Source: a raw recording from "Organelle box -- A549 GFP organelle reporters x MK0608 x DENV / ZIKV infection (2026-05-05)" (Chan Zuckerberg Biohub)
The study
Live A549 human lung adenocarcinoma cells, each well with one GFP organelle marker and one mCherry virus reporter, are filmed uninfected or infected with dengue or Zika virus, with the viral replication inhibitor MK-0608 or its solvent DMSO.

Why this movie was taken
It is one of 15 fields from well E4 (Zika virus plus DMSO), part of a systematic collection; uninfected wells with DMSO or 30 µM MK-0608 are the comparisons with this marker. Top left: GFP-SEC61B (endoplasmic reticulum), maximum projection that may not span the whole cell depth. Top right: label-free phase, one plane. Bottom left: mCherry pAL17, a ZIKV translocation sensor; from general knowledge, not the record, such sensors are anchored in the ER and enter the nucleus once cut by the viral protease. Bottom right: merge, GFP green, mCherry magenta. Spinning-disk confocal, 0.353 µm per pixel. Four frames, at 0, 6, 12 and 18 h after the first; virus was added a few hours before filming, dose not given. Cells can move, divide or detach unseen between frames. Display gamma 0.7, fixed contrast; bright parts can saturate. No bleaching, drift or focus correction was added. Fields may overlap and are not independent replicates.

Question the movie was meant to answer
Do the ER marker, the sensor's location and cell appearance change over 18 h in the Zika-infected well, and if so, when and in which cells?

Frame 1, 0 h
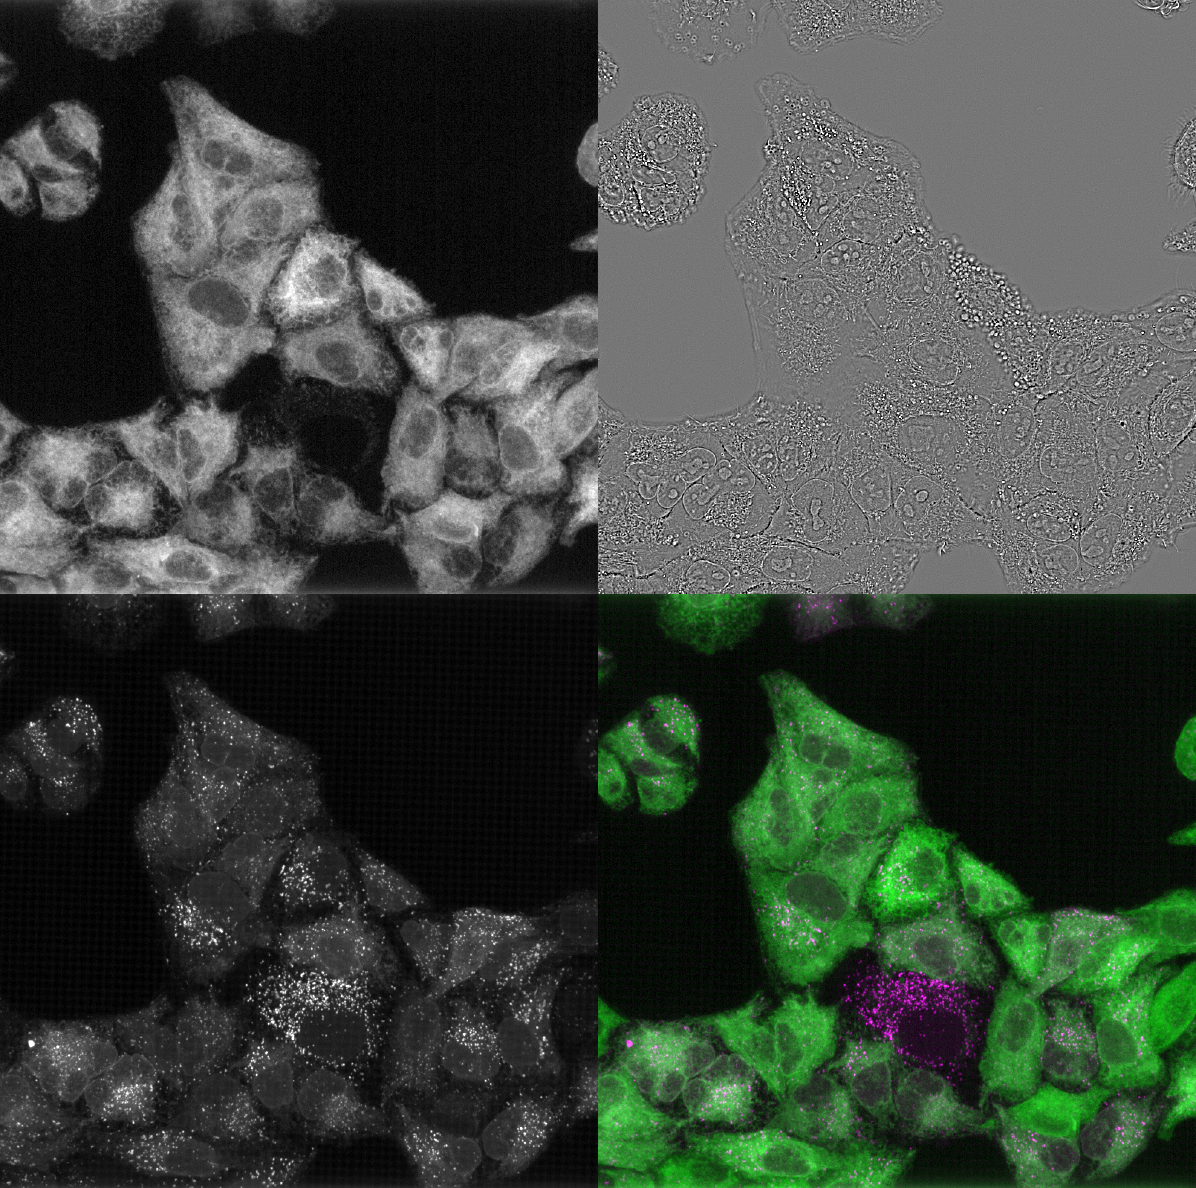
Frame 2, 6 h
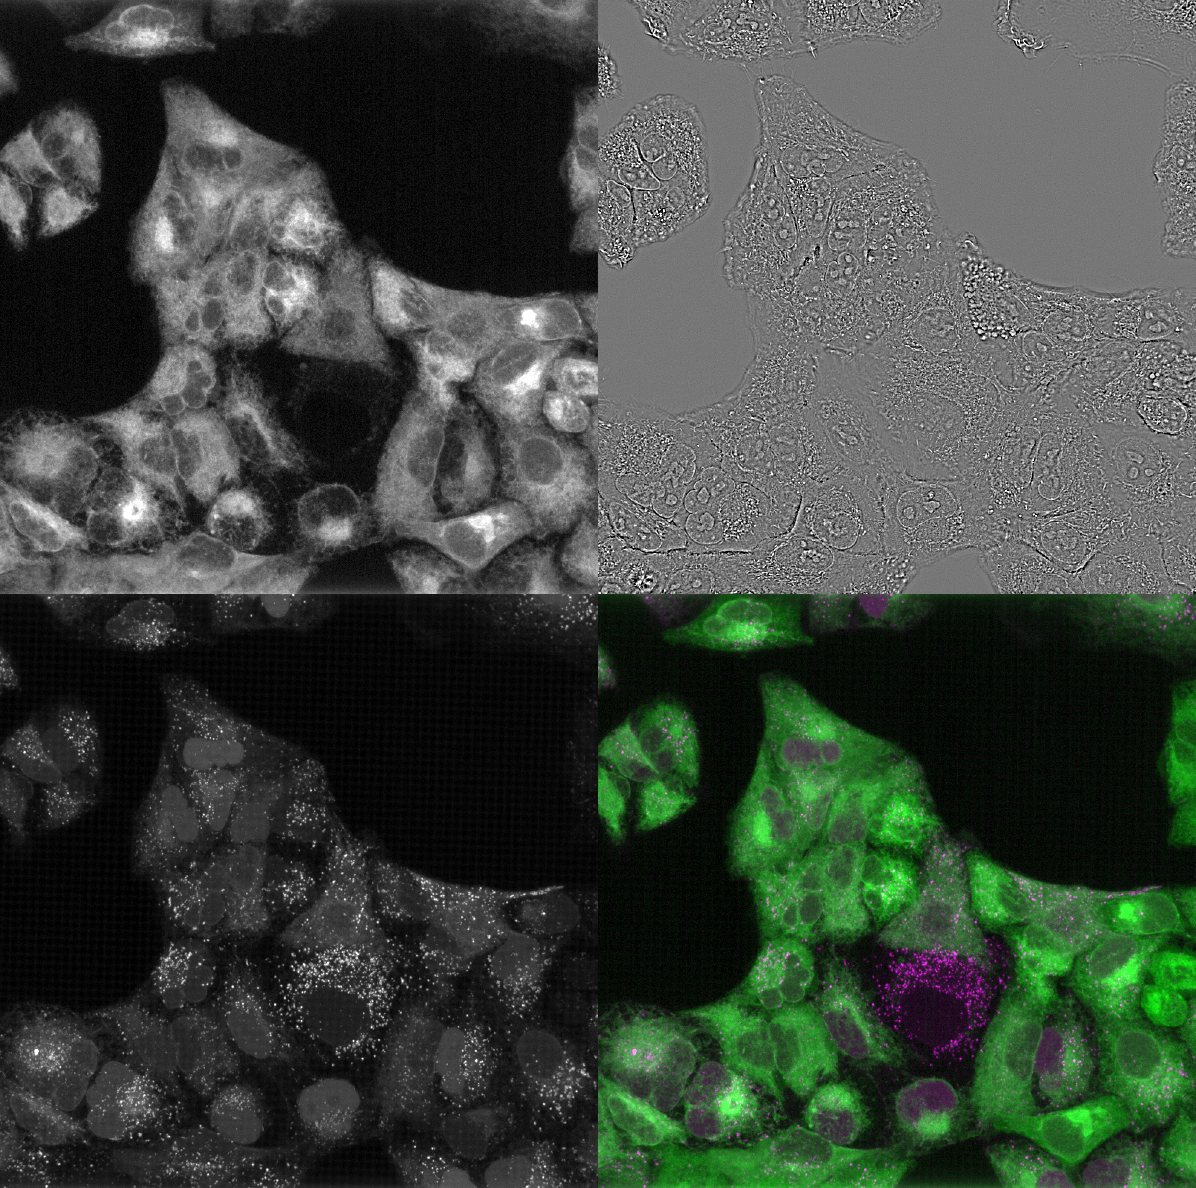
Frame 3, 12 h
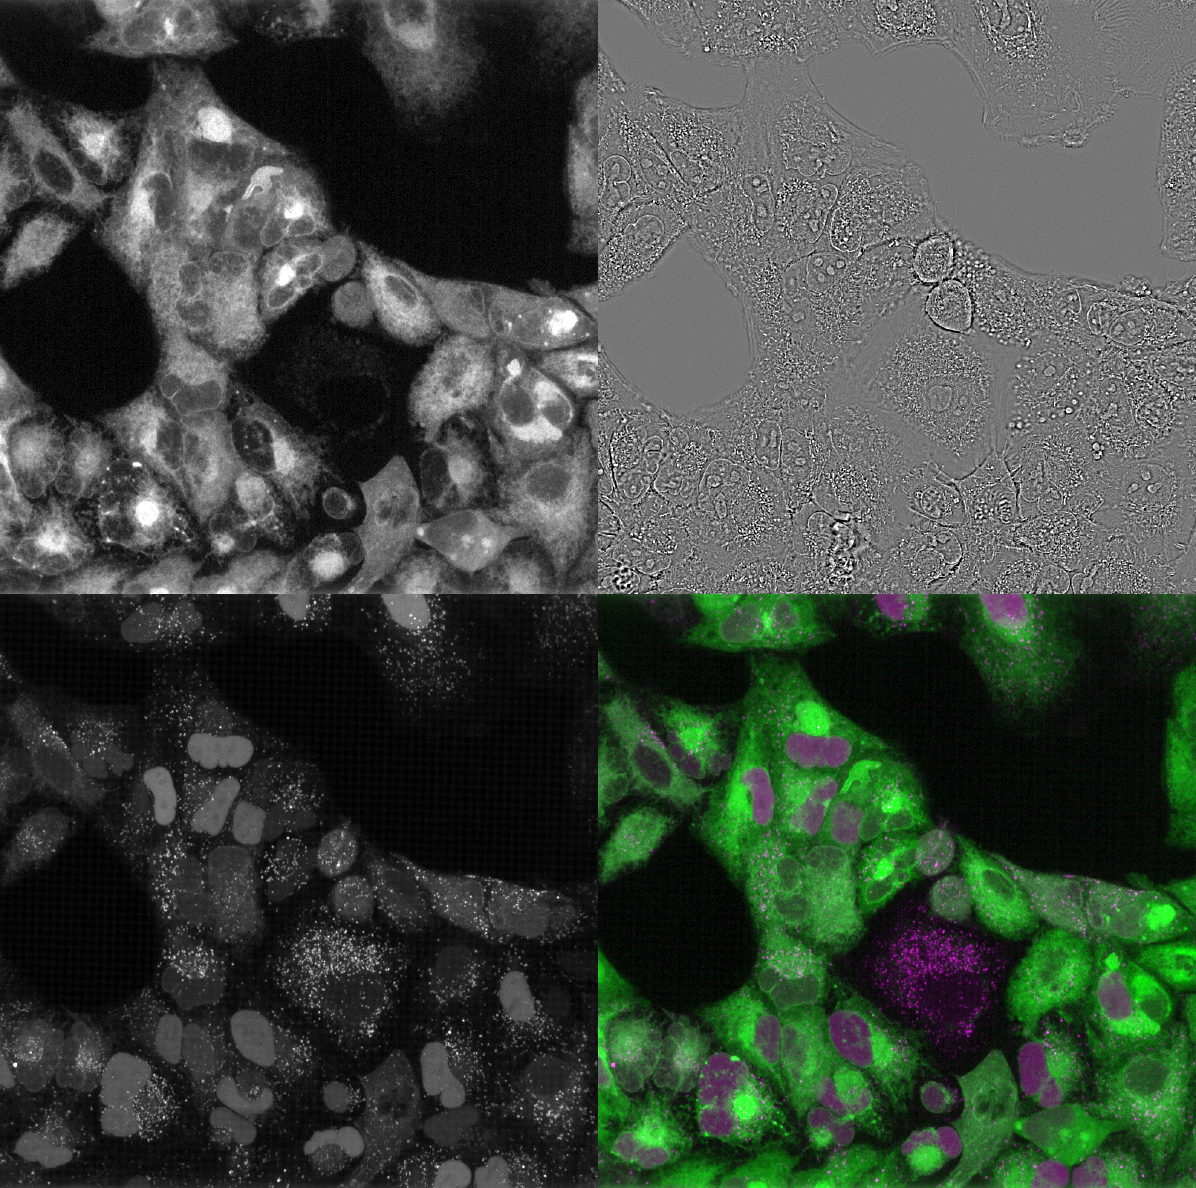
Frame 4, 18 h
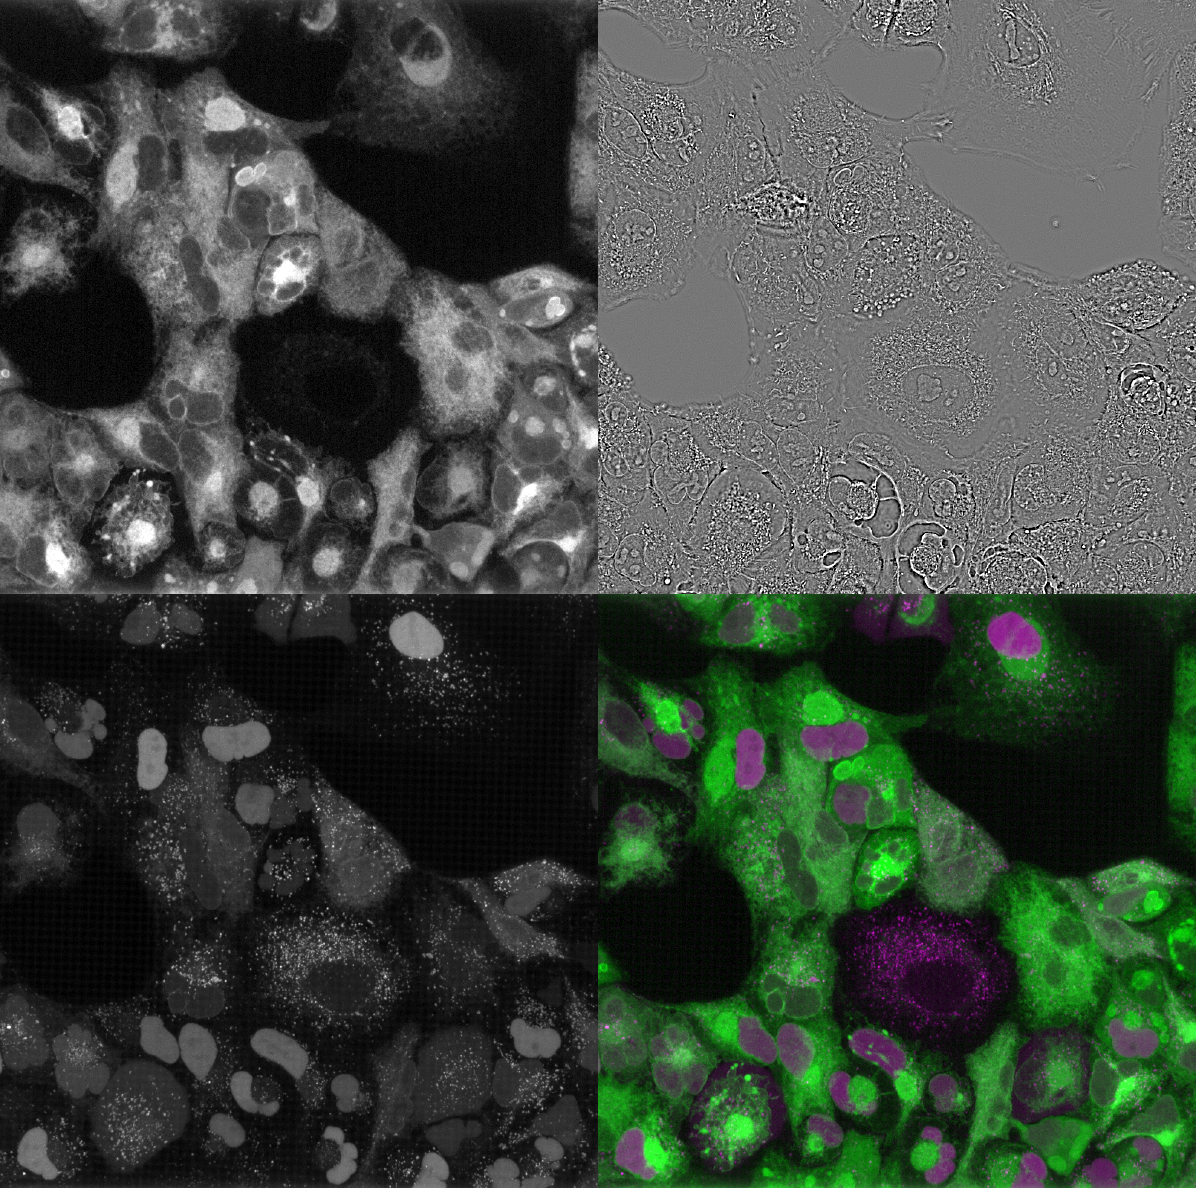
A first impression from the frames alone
Condensed ER may break into discrete spheres, while a nearby cell may do the reverse. At 12 h one right-hand cell has a broad, smooth SEC61B crescent cupping sensor-filled nuclear lobes. At 18 h a cell in nearly the same place, still with sensor-positive nuclear lobes, has several separate round SEC61B globules in an otherwise even cytoplasm. The spindle-shaped cell has several small globules at 12 h and apparently a single larger patch at 18 h. If identities hold, dense ER is plastic late in infection and can divide or fuse, instead of only compacting. Smooth round shapes with sharp edges suggest surface-tension-like behaviour or membrane-bounded bodies, such as ER-phagy cargo or cytosolic bodies enclosed in ER; this is inference.

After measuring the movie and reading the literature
Infected cells' dense ER becomes several round bodies
In four views of one Zika-infected well of human lung cells, the endoplasmic reticulum gathers into dense masses and round bodies not seen in two uninfected views, but pictures six hours apart show only one clear cell in which a mass gave way to smaller bodies.

First, what could not be shown. Division or fusion needs unbroken cell identity, stacks and finer timing; none is available. The one population test I could add came out against a merging-led account, and does not prove splitting either.

What is seen is late ER condensation. In 4 of 4 fields of the Zika well, bright SEC61B masses and round bodies appear by 6 h and are plain at 12-18 h; 2 of 2 uninfected fields show no such rise. At a strict threshold, 81 large masses at 18 h compare with none in controls. There is one well per condition, so infection and well cannot be separated.

The individual stories are weaker. The crescent cell at 12 h has one sensor-bright nucleus and a dim compartment probably belonging to a neighbour. Its best match at 18 h, 16 µm away, has nearly equal nuclear area, but a second bright nucleus also vanished nearby. The globules hold about half of the excess signal of the lower crescent. The spindle cell stays in place: one mass at 6 h, smaller bodies at 12 h, and a globule plus an edge band at 18 h, not one patch. Its 12 h body count depends on threshold. So one clear cell and one ambiguous cell support break-up, and one supports later enlargement or coalescence.

Elsewhere, cells B and D keep an enlarging central mass, while cell C's shrinks as satellites enlarge. Across Zika fields, 103 of 165 masses have one successor after 6 h, 48 several and 14 none; traced backward, 123 of 190 have one predecessor, 36 several and 31 none. Links rest on position overlap, and 3 of 10 control links were also 'several'. In 15 displayed 'several' links, about 12 still hold a dominant mass. Persistence is the commonest outcome; direction is unresolved.

The maximum projection could make connected lobes look separate or separate bodies look fused. It cannot readily explain the infected-control difference.

The nearest paper opened, PMC10754076, describes Zika ER clusters growing, merging and converging, with division rarely recorded. PMC7708840 reports the dense crescent; PMC8026990 shows stress-induced spherical ER whorls with this marker. What remains new is one to two cells suggesting late break-up.

I infer virus-associated ER clustering (about 0.6); late reversal as a real event is about 0.15. Viral identity, surface tension, enclosing membranes and ER-phagy are untested. Stacks every few minutes with dsRNA, LC3 and LAMP1 markers, and photobleaching of a globule, would decide.

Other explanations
1) Late break-up or dispersal and re-forming of dense ER (about 0.15 as a real, distinct event; can coexist). For: spindle 6 to 12 h, A if identity holds, cell C's shrinking mass. Against: parent mass usually persists; A's signal not conserved; overlap links do not establish identity.
2) Wrong-cell match for A (about 0.25 for that cell). For: a second bright nucleus vanished nearby. Against: matched area and sensor, shorter move.
3) Projection or reorientation: separate-looking spheres may be connected lobes, or apparent fusion may be overlap. Cannot be excluded without stacks.
4) ER-stress whorls or organised smooth ER (about 0.15, may overlap with the main account). For: GFP-SEC61B labels spherical whorls. Against GFP expression alone: controls with the same marker lack the bodies.
5) ER-phagy cargo, lysosomal or cytosolic bodies, dying cells: no marker, cannot tell.
6) Surface-tension-like behaviour: roundness is seen; flow, fusion kinetics and recovery are not.
7) Drift, bleaching, saturation: do not explain the infected-control difference. A well effect other than infection cannot be excluded: one well per condition.

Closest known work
NEAREST: PMC10754076 (opened, keyword passages): live SIM every 2 min of Zika-infected cells; ER clusters appear at several sites, grow, merge and converge near the nucleus; 'division event of RCs has been rarely recorded'. Same: several dense ER clusters, single masses. What is left as new: one clear cell (perhaps two) whose mass gives way to separate smooth bodies later on, in A549; not established as division.
PMC7708840 (opened, passages): fixed STED, U87 cells 48 h after Zika; dense SEC61B-GFP/ER crescent overlapping dsRNA. Same crescent; no time course or splitting in passages read.
PMC8026990 (opened, passages): drug-induced ER-stress whorls, spherical, marked by GFP-SEC61B; no Zika.
PMC9640912 (opened, passages): live dengue protease reporter with ER marker; perinuclear ER signal rises; no globules in passages read.
PMC12699421 (opened, short text only, no match).
PMC8435300, PMC11157723: abstracts in search results only.

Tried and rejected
A first globule count failed to separate infected from control fields: it counted ordinary ER texture. Its replacement separates them, but was built after seeing that failure and the images, misses some visible bodies and also marks round central masses. Texture as a test of 'even cytoplasm' was inconclusive: CV 0.09-0.26 in the suspect cells and 0.11-0.17 in ordinary ER. Counts at a looser threshold joined bodies. Overlap linking, added as the missing test of direction, came out against a merging-led reading; it joins neighbours, misses moved cells (including A at 12 to 18 h) and is not identity tracking. It gives 'several' in 3 of 10 control forward links at the loose threshold, so such links have an ordinary error rate similar to Zika's 29%; the few control masses make that rate imprecise. My first draft's statement that other fields favour merging is withdrawn.

